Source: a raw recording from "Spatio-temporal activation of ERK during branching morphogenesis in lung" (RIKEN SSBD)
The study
The authors image ERK activity in embryonic mouse lung epithelium (strains listed: hyBRET-ERK-NES, Slc:ICR) with a FRET biosensor. In separate movies they compress isolated buds parallel or perpendicular to their long axis, stretch or compress planar cultures, or image actin with a MEK inhibitor.

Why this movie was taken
It is the parallel case. A bud tip of isolated epithelium, in Matrigel with 500 ng/mL FGF1, sits in a silicone chamber compressed uniaxially by 33% parallel to the bud's proximal-distal axis. Two-photon, one plane. Left: YFP (FRET) emission of cytoplasmic hyBRET-ERK-NES, grey; nuclei unlabelled. Right: YFP/CFP ratio, higher meaning more ERK activity, blue (1.37) through green to red (2.00), brightness following fluorescence; colour in dim areas or debris is unreliable, and colours cannot be compared between movies. 0.707 µm/pixel; 21 frames, 2 min grid, 0 to 40.7 min. Frames 1-10 (0-18 min) precede compression, applied between 18 and 22.4 min; frames 12, 17, 20 and 21 (22.4, 32.3, 37.4, 40.7 min) follow. Other frames are black (no image). Archive labels for these four (2, 10, 20, 30 min after compression) differ from the file clocks. They are separate, manually refocused acquisitions, unregistered, so position, section and brightness can jump.

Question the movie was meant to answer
Does compression parallel to the bud axis change bud shape or ERK activity, and if so where and when?

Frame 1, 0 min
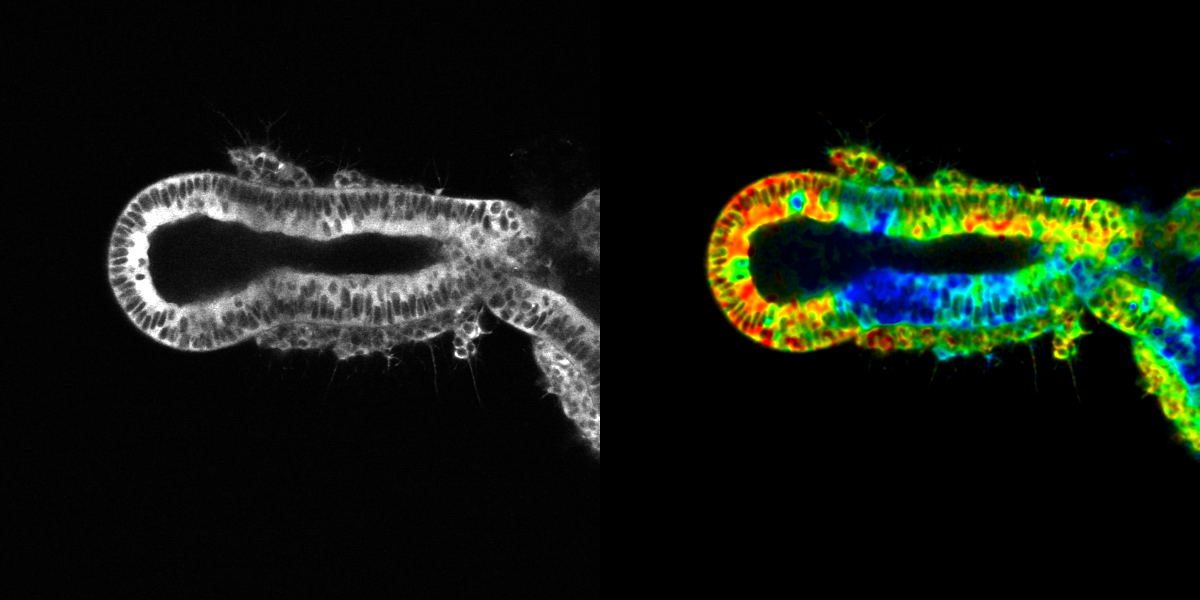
The tissue is a bud of embryonic lung epithelium: a single layer of tall, tightly packed cells around a fluid-filled lumen, with apical surfaces facing inward and basal surfaces facing the Matrigel. The unlabelled nuclei appear as dark, radially elongated gaps lying mostly toward the basal side, leaving a nucleus-free apical band. In the lung, mesenchymal FGF10 drives bud outgrowth through FGFR2 and ERK; here FGF1 in the medium substitutes, so ERK differences within the bud need not reflect a localised ligand source.

Before any load, ERK activity is already patterned. The rounded, distended tip has a high biosensor ratio around most of its arc, with scattered lower cells. The stalk behind it is lower but asymmetric: one wall holds a broad low-activity domain, while the opposite wall is mixed and rises again proximally. A neighbouring branch at the junction also contains a low-activity stretch. Loosely attached cells outside the stalk extend thin protrusions into the gel; they are possibly residual mesenchyme, and should be judged separately.

High ERK thus coincides with outward curvature, but one frame cannot say which causes which. Squeezing along the long axis will test whether changing tip shape or cell strain shifts ERK, against this pre-compression baseline.

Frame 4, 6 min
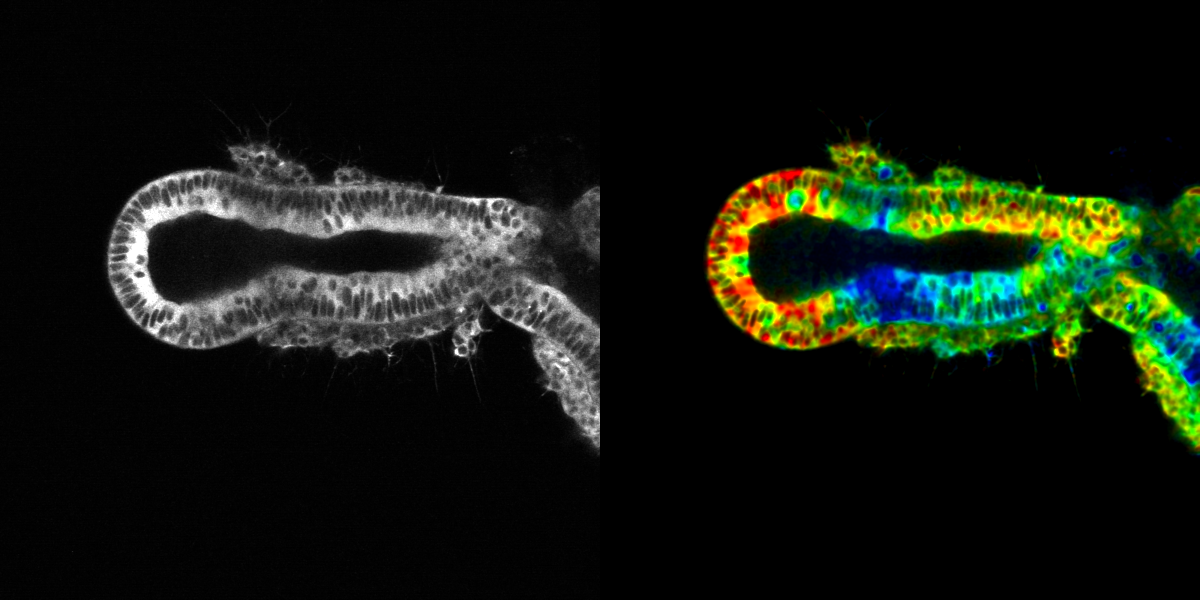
The bud holds its shape while ERK activity shifts slowly within the stalk, so the unloaded tissue has a stable overall pattern but not a frozen one. In the wall with the broad low-activity domain, the biosensor ratio creeps up over successive frames on both flanks: in the proximal part, and in the cells that border the tip. The lowest activity is left in a smaller core at the neck, where this wall already bulges gently into the lumen. The low stretch of the opposite wall also rises slightly, but one narrow, radially spanning cell or cell pair stays low beside higher neighbours, so ERK is set partly cell by cell even with FGF1 supplied to all.

The tip stays high with only patchy cell-to-cell flicker and hardly rises, which argues against a uniform bleaching drift. The stalk rise is probably a slow recovery of signalling, and no travelling wave is visible. A low spot in the tip wall persists. Two nucleus-like bodies that exclude the sensor lie side by side in it, so it may be a recently divided pair of cells, but that is a guess. A small stalk increase after loading could therefore be this same drift.

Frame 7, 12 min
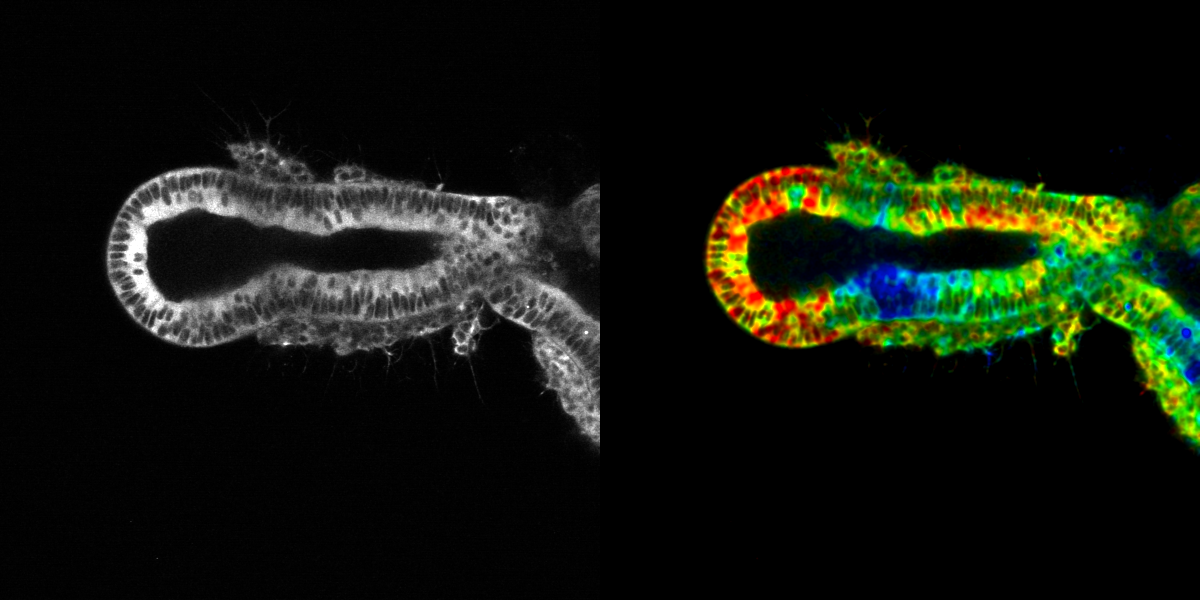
The stalk epithelium continues its slow, unprovoked rise in ERK activity while the bud's outline, lumen and neck hold steady, so no large shape change is needed to drive it. In the wall with the broad low-activity domain, proximal cells move from low to intermediate biosensor ratio, most clearly by 10 min. In this interval the domain contracts mainly from its proximal side toward the compact core at the neck. The core's centre lies at the bottom of the display scale, so a small rise there could be hidden. The opposite wall also rises, and its narrow radial low cell or pair becomes less extreme but remains below its neighbours.

This graded retreat could reflect cells recovering separately after an earlier dip, or neighbours activating one another, as ERK activity spreads from cell to cell in mouse epidermis (PMC4337632); the frames do not separate the two. The nearly constant tip argues against a simple uniform ratio drift.

The tip stays high and creeps up very slightly; individual patches flicker in both directions, without a dip of the tip as a whole. Its low spot, with the paired nuclei, recovers slowly but remains well below its neighbours, and no division is resolved. The pre-load baseline is therefore still climbing in the stalk.

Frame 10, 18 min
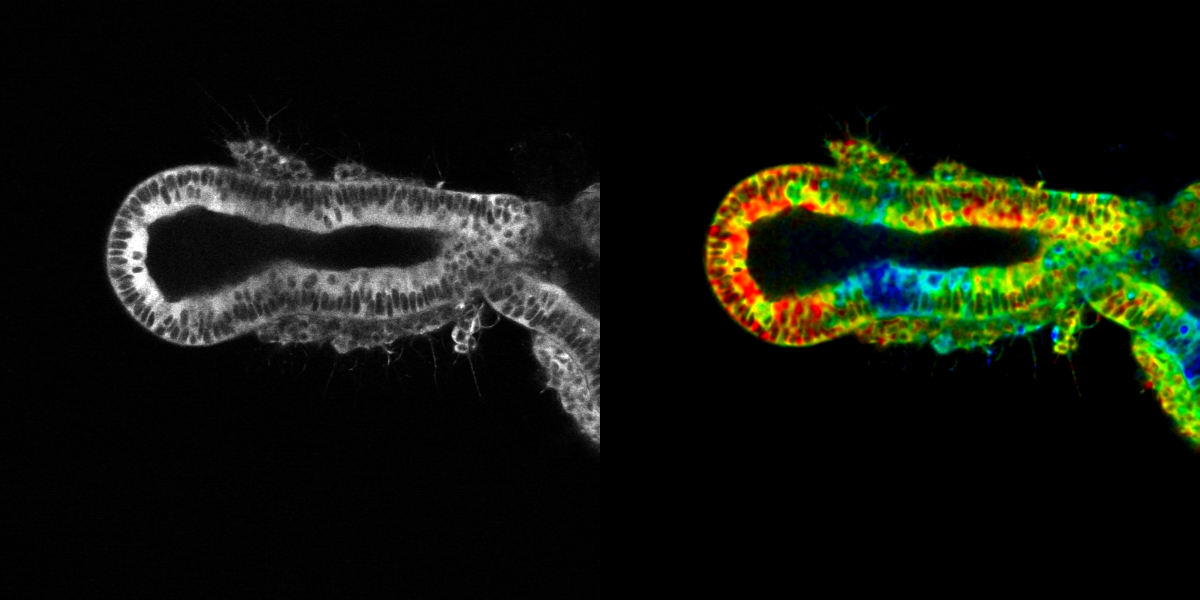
The stalk epithelium keeps recovering ERK activity without any load, and the low core at the neck now shrinks from both ends. Cells bordering it on the proximal side rise from low to low-intermediate biosensor ratio between 12 and 16 min, and those further proximal become intermediate to high. Cells on the side facing the tip rise as well, so the core loses roughly a third of its length and its centre begins to lift off the bottom of the scale. Over the whole unloaded period the proximal edge has retreated about 60 µm and the tip-side edge about 15-20 µm. This is an uneven, two-sided shrinkage rather than a wave crossing the tissue.

Within the recovering stretch, a few rounded cells beside the lumen lag behind their neighbours. Nuclei in such epithelia move apically to divide, but no division is seen and these nuclei keep excluding the sensor, so mitosis is not supported. The narrow low cell or pair in the opposite wall also persists.

The tip fluctuates but stays high; the paired nuclei in its low spot now stand apart more distinctly, and their cells are still below the surrounding ratio. Bud shape is unchanged. This is the last unloaded frame: a further stalk rise would fit the existing drift, whereas a tip change sustained beyond its patchy flicker would be better evidence of a mechanical response.

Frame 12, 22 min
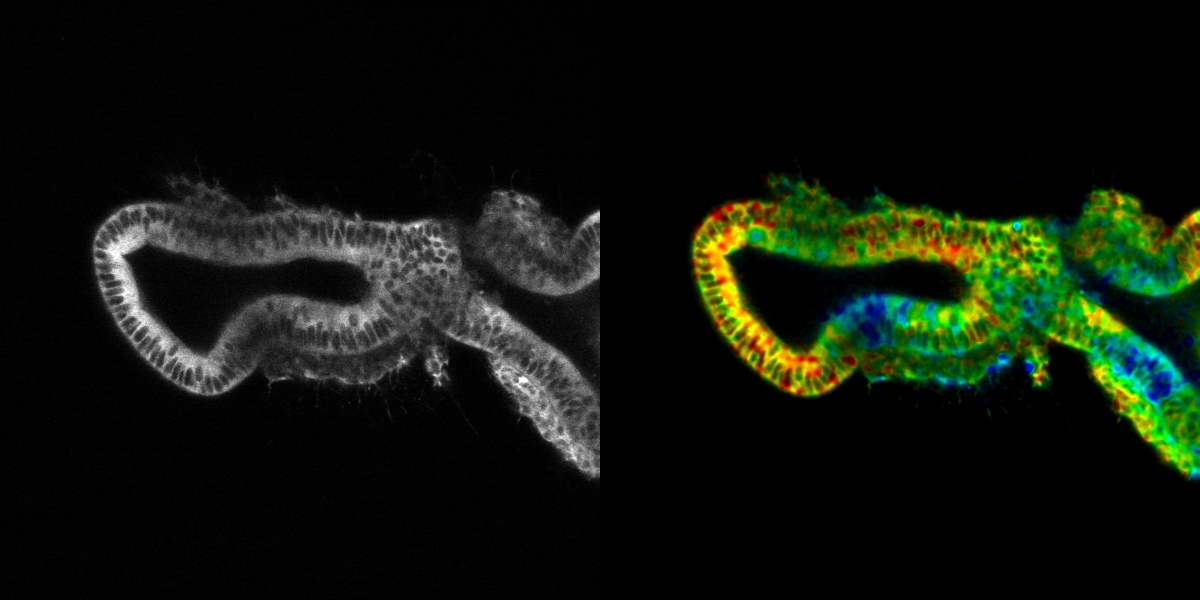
The bud has taken up the load mostly by bending rather than shortening uniformly. The lumen is about 17% shorter along the axis, less than the nominal 33%, though refocusing may have changed the section. The rounded tip has become a flatter, oblique distal face between two tighter shoulders; the face still bows outward, but its basal outline now has a radius of about 135 µm instead of about 53 µm. Next to the tip, the wall carrying the low-ERK core has folded further into the lumen, making it roughly triangular. Fluid in the lumen probably resists collapse, so the epithelium buckles at the narrow neck; the sheet stays continuous.

ERK activity falls modestly across the tip: its apical band drops from a high to a high-intermediate biosensor ratio, with scattered high cells left. This is not specific to the flattened face, because the shoulders fall too, and so does the opposite stalk wall, most of all beside the tip. A refocused section could produce such a shared dip, so this frame gives no clear mechanical response. The core stays low on the fold. It was low before loading, so the new fold did not create it; but it already sat on a gentle inward bulge, so a link between low ERK and inward curvature is not excluded. Proximal to it, the stalk remains mixed.

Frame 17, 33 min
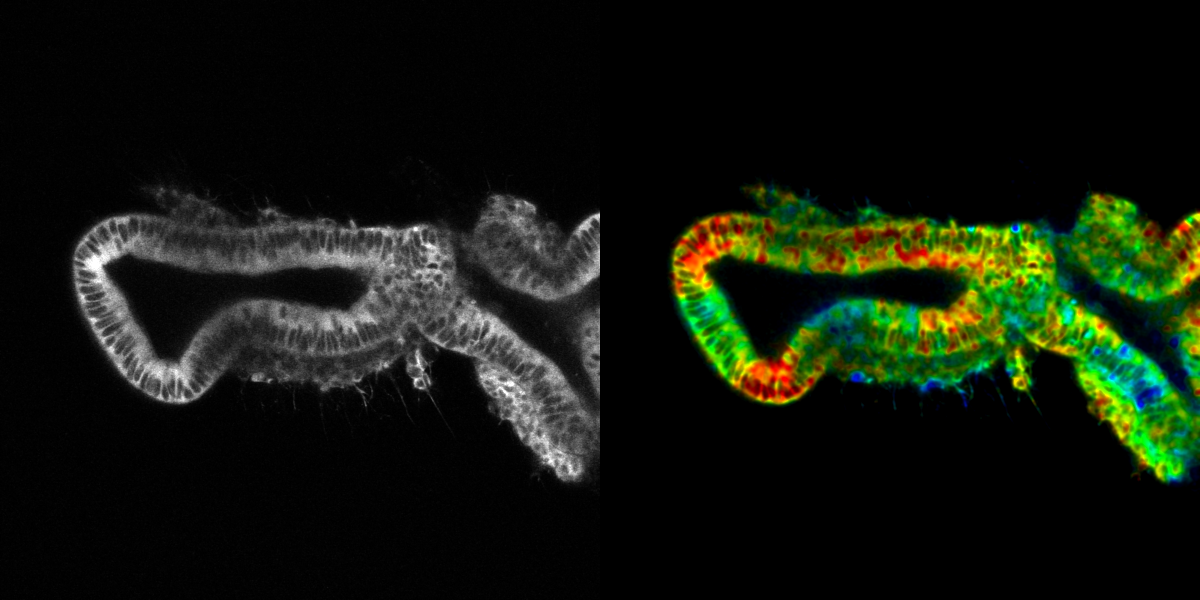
The tip epithelium has now split its ERK activity to match its new shape. Cells along the distal face fall to an intermediate biosensor ratio through most of their height, while those in the two curved shoulders rise to high. The bend formed by about 10 min earlier, but the face has gone on flattening: its basal outline is now close to straight, with a radius of roughly 250 µm, and its cells are taller. The first curvature change preceded the ERK split, and continued flattening accompanied it. The earlier dip in the shoulders was therefore transient.

Opposite changes in adjoining cells under the same FGF1 argue against a global loss of ligand or ratio drift, though a refocused section could contribute. Probably, flattening removes a strain that outward curvature places on tall cells, and that strain supports signalling through FGFR or adhesions; cell strain is not measured here.

The low core on the inward fold partly recovers, and the stalk on both sides regains roughly its last unloaded level. This restores the pre-load state rather than exceeding it, so it is weak evidence of a mechanical response.

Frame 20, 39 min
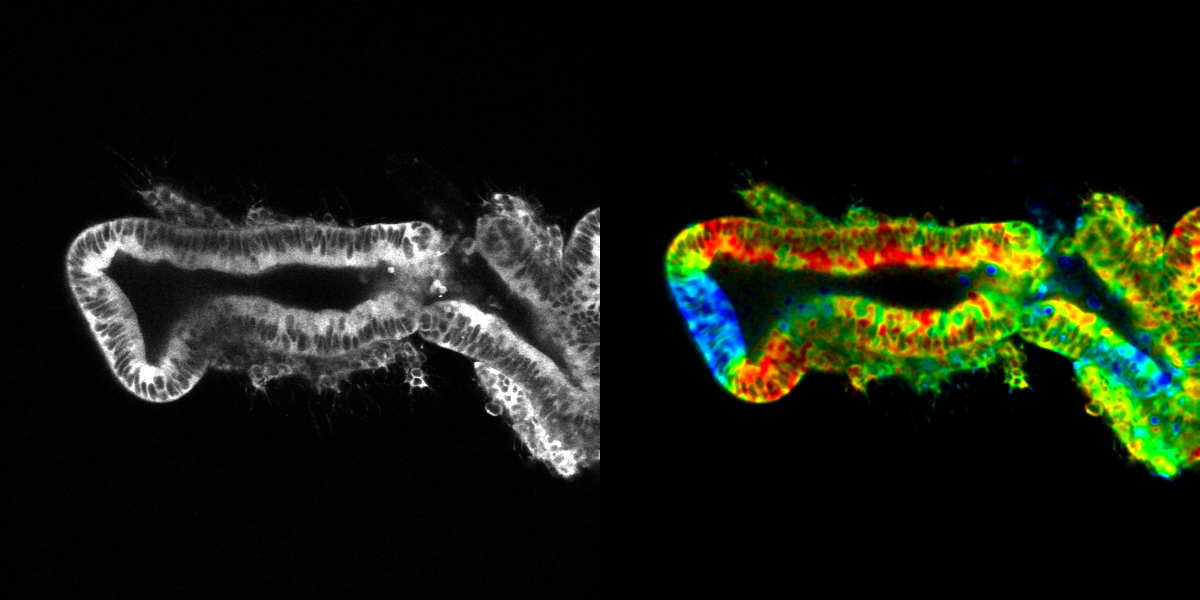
The distal face has now lost most of its measured ERK activity: its cells fall from an intermediate to a low biosensor ratio through their full height. The domain ends sharply at both shoulders, and fluorescence stays strong there, so dimming does not explain the fall. Flattening has also run to completion: the basal outline is nearly straight and the apical surface bows into the lumen. More than half of the loss since 22 min comes within these last 5 min, well after the first bending but together with the final flattening. The course could reflect the continuing shape change, gradually weakening receptor or adhesion signalling with phosphatases then resetting ERK and the sensor, or both.

The link to curvature is imperfect. The shoulder beside the former core stays high, but the outermost bend of the other drops toward intermediate, with high activity remaining just proximal to it.

The old core has nearly gone, and both stalk walls rise above their unloaded level, so the inward fold does not hold ERK low. A low domain persists in the neighbouring branch. Because comparable low domains existed before loading, an intrinsic ERK fluctuation remains possible, although its match to the flattened face favours a mechanical response.

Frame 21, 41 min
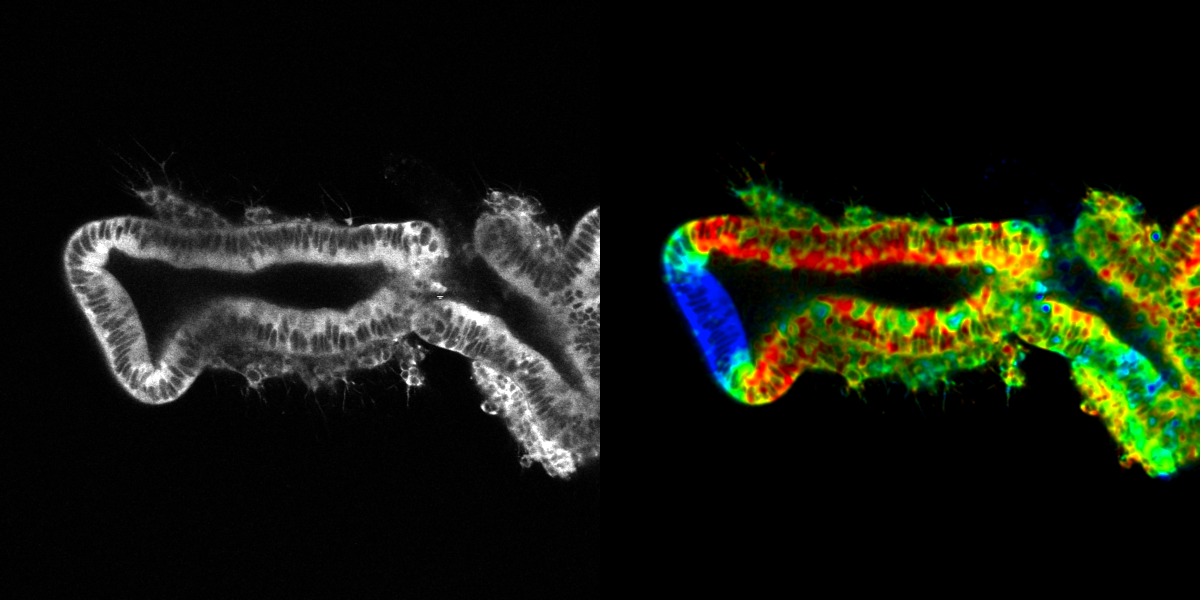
The low-ERK state deepens in the flattened distal face and advances into both shoulders while the bud's shape barely changes. The face's biosensor ratio reaches the bottom of the scale, so its true minimum is hidden. The low domain lengthens from about 80 to 110 µm in roughly 3 min. In the shoulder away from the former core, the outermost bend itself falls to low-intermediate. In the shoulder beside the former core, only the flank facing the flattened face falls, while the outermost bend and the cells proximal to it remain largely high. Fluorescence remains strong, so dimming is not the cause.

Cells on these bends lose ERK while still curved, so the 32 min match between shoulder curvature and high ERK was temporary, and curvature alone does not set activity. Inhibition may be spreading between neighbours, or cells may be responding with different delays; two refocused sections cannot distinguish these.

Both stalk walls remain largely high, and the neighbouring branch's low domain partly recovers, arguing against a general ERK decline. Compression therefore bends the tip, which goes on flattening while ERK is lost locally over about 20 min. A mechanical cause is plausible, but one bud without an unloaded control cannot exclude intrinsic fluctuation.

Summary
Embryonic lung epithelium is a sheet of tall cells around a fluid-filled lumen. FGF1 signals through FGF receptors to ERK, and here it bathes the whole bud, so local ERK differences need another source. In similar mouse lung explants under uniform FGF10, ERK is higher where the epithelium curves outward (PMC11364422).

From 0 to 18 min, without load, the tip was rounded with high, flickering ERK activity. One stalk wall held a low domain that shrank from both ends, faster proximally, to a core on a gentle inward bulge at the neck. By 22 min, after compression, the tip had become a flatter, oblique distal face between two tight shoulders, and the core's wall had folded further into the lumen. ERK was only modestly lower in the tip, and parts of the stalk dipped too. At about 32 min the face was intermediate while the shoulders were high. By 37 min the face was low, and by 41 min it was at the bottom of the scale, with one shoulder bend and the near flank of the other falling too. The face kept flattening, from gently outward-bowed at 22 min to essentially straight by 37 min. The stalk ended above its unloaded level, so the initial tip-high, stalk-low pattern had largely reversed. Strain-sensitive input to FGF or adhesion signalling is a probable link, but it was not measured.

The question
The movie answers partly. Shape clearly changes: frame 12 (22 min), compared with frames 1-10, shows the flattened tip, tight shoulders and inward fold, and flattening continues through frames 17 and 20, although refocusing may alter the section. ERK activity also changes, mainly as a loss in the flattened distal face. The fall in frame 12 is slight and not specific to the face; the loss is distinct in frame 17 (32 min), strong in frame 20 (37 min) and deepest in frame 21 (41 min). It therefore lags the first bending and proceeds alongside further flattening over about 20 min. The stalk rise began before loading and is weak evidence of a response. In the companion bud compressed perpendicular to its axis, the tip stays outward-curved and ERK is higher across the bud 20-30 min later, with no tip-confined loss. That fits a direction-dependent response, but it is a different bud that started with low ERK. Causation remains open: this is one bud with no unloaded control, similar low domains arose without load, and onset between 18 and 22 min was not imaged.

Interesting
First, the low-ERK state reaches into the shoulders while they are still curved. Inhibition may spread between neighbours, or cells may respond with different delays. The fall is clear, its spread uncertain. Continuous registered volumes, with ADAM17 or EGFR inhibition to block a possible neighbour relay, would help separate these.

Second, the unloaded stalk domain shrinks unevenly, its proximal edge retreating about 60 µm and its tip-side edge 15-20 µm in 18 min, with a few single cells lagging. This could be a relay between cells or a graded recovery from an earlier dip. The retreat is well supported, the mechanism is not. Long unloaded recordings with single-cell tracking, with and without those inhibitors, would test it.

Third, the wall that folded inward contained the low-ERK core, while the opposite wall stayed nearly straight. Low ERK might make the wall easier to bend, but that wall already bulged inward there before loading, and off-axis loading could also explain it. Confidence is low. Compressing many buds and comparing fold position with prior ERK and prior shape, then repeating with a MEK inhibitor or optogenetic ERK control, would test this.

